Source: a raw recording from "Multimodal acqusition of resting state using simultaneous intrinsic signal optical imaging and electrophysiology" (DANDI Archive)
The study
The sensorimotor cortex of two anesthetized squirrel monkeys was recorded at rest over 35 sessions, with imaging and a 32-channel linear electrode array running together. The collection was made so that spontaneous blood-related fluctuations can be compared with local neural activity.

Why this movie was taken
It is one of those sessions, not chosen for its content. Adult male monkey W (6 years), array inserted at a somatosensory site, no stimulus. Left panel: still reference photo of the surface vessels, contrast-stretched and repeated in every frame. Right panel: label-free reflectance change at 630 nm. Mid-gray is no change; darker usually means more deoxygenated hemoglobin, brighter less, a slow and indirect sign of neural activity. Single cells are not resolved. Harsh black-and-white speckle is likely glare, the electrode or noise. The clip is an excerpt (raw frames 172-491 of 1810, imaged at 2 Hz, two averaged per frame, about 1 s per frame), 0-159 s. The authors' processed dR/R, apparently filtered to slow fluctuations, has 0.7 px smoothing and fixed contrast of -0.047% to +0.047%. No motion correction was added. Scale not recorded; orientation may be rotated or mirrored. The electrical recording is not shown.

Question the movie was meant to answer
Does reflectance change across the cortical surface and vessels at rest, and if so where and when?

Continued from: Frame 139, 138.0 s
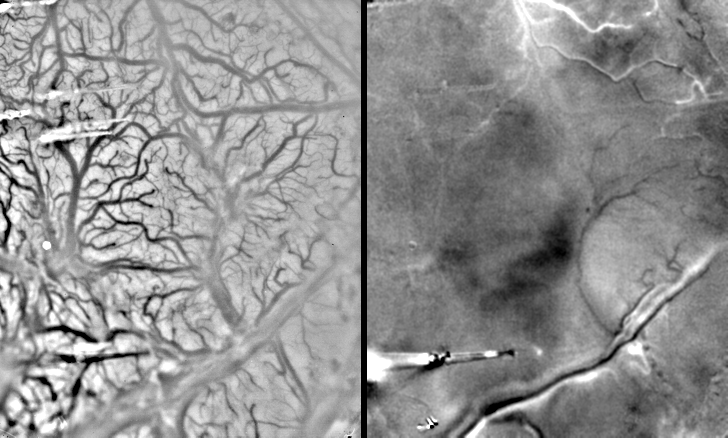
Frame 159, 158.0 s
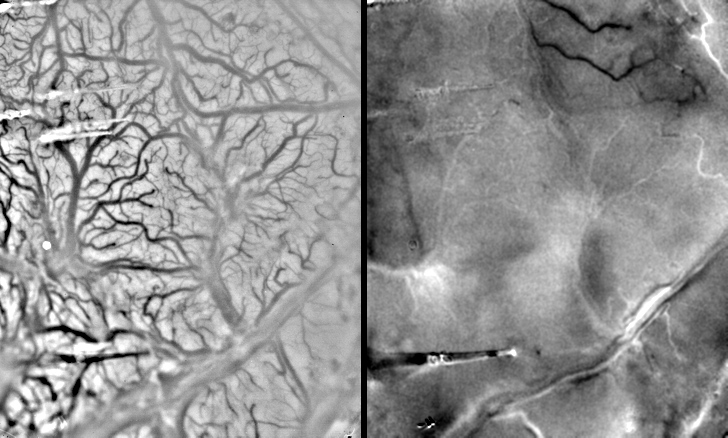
The curved vessel's territory goes through a dark cycle that could be arteriolar dilation. The vessel, its fan and the coiled branches beside the trunk darken strongly together by 145 s, probably holding more blood, while the enclosed tissue stays at or above baseline. All fade by 155 s as that tissue dims. The junction is darkest at about 144 s, the curved vessel at 145-146 s, and the outer branch toward the field's edge at 147-148 s, still dark at 151 s. That outward order opposes drainage toward the trunk; it resembles the upstream spread of pial artery dilation seen in mice (PMC7481125), if blood enters from that edge. Most earlier fronts ran the other way, so I called this vessel venous too firmly, yet cannot call it arterial; a bright sliver beside the junction at 145-148 s suggests an accompanying vessel.

The tortuous loop, just beyond that outer branch, does the opposite: it is bright from 136 s to about 152 s, with a sharp boundary where the two meet, and turns dark only at 155 s. The loop ends the separate tree, which dims and darkens first in its main branch at 152-154 s and last in the loop, consistent with a spreading dilation, while a neighboring edge vessel flips from dark to bright.

Central parenchyma clears by 148 s. A smaller patch nearer the left confluence then darkens and fades as that confluence brightens. The regional swings remain out of phase, but the average over the field hardly varies, as if removed in processing, so a cortex-wide component could not appear here.

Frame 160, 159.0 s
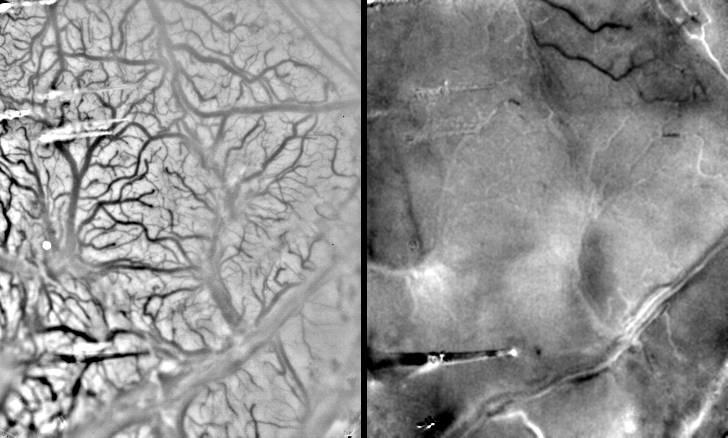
The tissue and smaller vessels hold nearly the same state over this last second, as expected for blood-volume and oxygenation swings that take many seconds. The parenchyma just inside the curved vessel remains dark up to that vessel's faintly bright edge, so deoxyhemoglobin or blood volume probably stays raised there, and the separate tree stays dark, consistent with arteries that are still dilated.

The large trunk changes more. Its broad bright core near the confluence dims and divides into thin bright and dark strands running along the vessel. In other veins, blood from different tributaries can flow side by side before mixing, so these may be streams of different oxygenation. The electrode's contrast changes about as much over the same second, so slight local movement cannot be excluded, but well-contrasted vessels elsewhere show no paired edges that would mark a shift of the whole brain.

The excerpt therefore ends with the territories still out of phase about a nearly constant field average; their neural origin cannot be judged without the electrical recording.

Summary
Anesthetized sensorimotor cortex receives oxygen through pial arteries and capillaries and drains into surface veins. Its blood volume and oxygenation fluctuate without a stimulus, through neural demand, arteriolar vasomotion or systemic rhythms. Here the visible fluctuations differed between regions, but the field average hardly varied (about 5% of a typical site's swing), as if a shared component had been removed in processing; a cortex-wide fluctuation could not appear, and some opposite signs may follow from that. The curved vessel beside the trunk was darkest near 21, 41, 69, 86 and 145 s and bright near 32, 51, 95 and 120 s, so its swings were irregular, with dark phases 17-28 s apart up to 86 s. It stalled near baseline around 77 s, almost vanished into the surrounding tissue near 102 s, was weakly dark around 133 s and near baseline again by 155 s. Its enclosed tissue sometimes matched it and sometimes opposed it; overall the two correlated moderately (about 0.5), with tissue together with or up to 2 s behind the vessel, not ahead of it as simple drainage of that tissue would predict. Central cortex, the left forked veins and the separate vascular tree kept other timing. Washout of deoxyhemoglobin along a vein explains some episodes; arteriolar dilation and narrowing explain others, especially 138-155 s. I changed my identification of this vessel several times, and it remains unresolved: the photo shows a broad vessel, while the changing line fills only part of its width. A shift of the whole brain is unlikely to explain the trunk's changes, because well-contrasted vessels elsewhere show no matching edges; wall movement or parallel streams could.

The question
Reflectance does change at rest, in both vessels and parenchyma, and the movie answers this clearly. The strongest credible changes run along the tortuous loop and curved vessel, which carry opposite signs at 0, 48, 68, 121 and 145 s. Parenchyma changes more weakly and broadly: a dark core inside the curved vessel at 44-48 s, dark tissue across the trunk at 64 and 121 s, and a dark crescent at 159 s. Timing is answered only partly: the signal is confined to roughly 0.01-0.09 Hz, so faster vasomotion is suppressed and one excerpt cannot establish a stable rhythm. Whether any change is shared across the whole cortex is not answered, because the field average appears to have been removed. The cause is not answered either: deoxyhemoglobin and blood volume are mixed, and the neural recording is not shown.

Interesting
First, the tortuous loop and curved vessel, apparently connected, change in almost perfect opposition (correlation about -0.9 with no delay), with a sharp sign boundary on the branch between them at 145 s; yet brightness travelled from the loop into that branch and on to the curved vessel at 40-46 and 86-92 s, though not at 73-75 s. The boundary could be where two vascular trees meet: tortuous collaterals do bridge neighboring pial arterial trees (PMC8980479), but veins can join too. I am confident of the pattern, not the cause, and removal of a field average pushes correlations negative (PMC5489207). Reanalysis with the average kept, laser speckle flow, two-photon diameter and a 570 nm blood-volume channel would separate the explanations.

Second, tissue changes stop sharply at the curved vessel (105-108, 129 and 138 s), perhaps marking a boundary between arterial supply territories. Confidence is moderate, since filtering or vessel shadow could sharpen the edge. Angiography with fluorescent tracer, or brief occlusion of one arteriole, could map the territories.

Third, parenchyma across the trunk darkens as its fine branches brighten (60-63 and 118-121 s), then both reverse. Arterioles may narrow and starve that tissue. Confidence is moderate to low. Two-photon diameter with tissue oxygen measurement, alongside the recorded electrical activity, would test whether neurons or vessels lead.

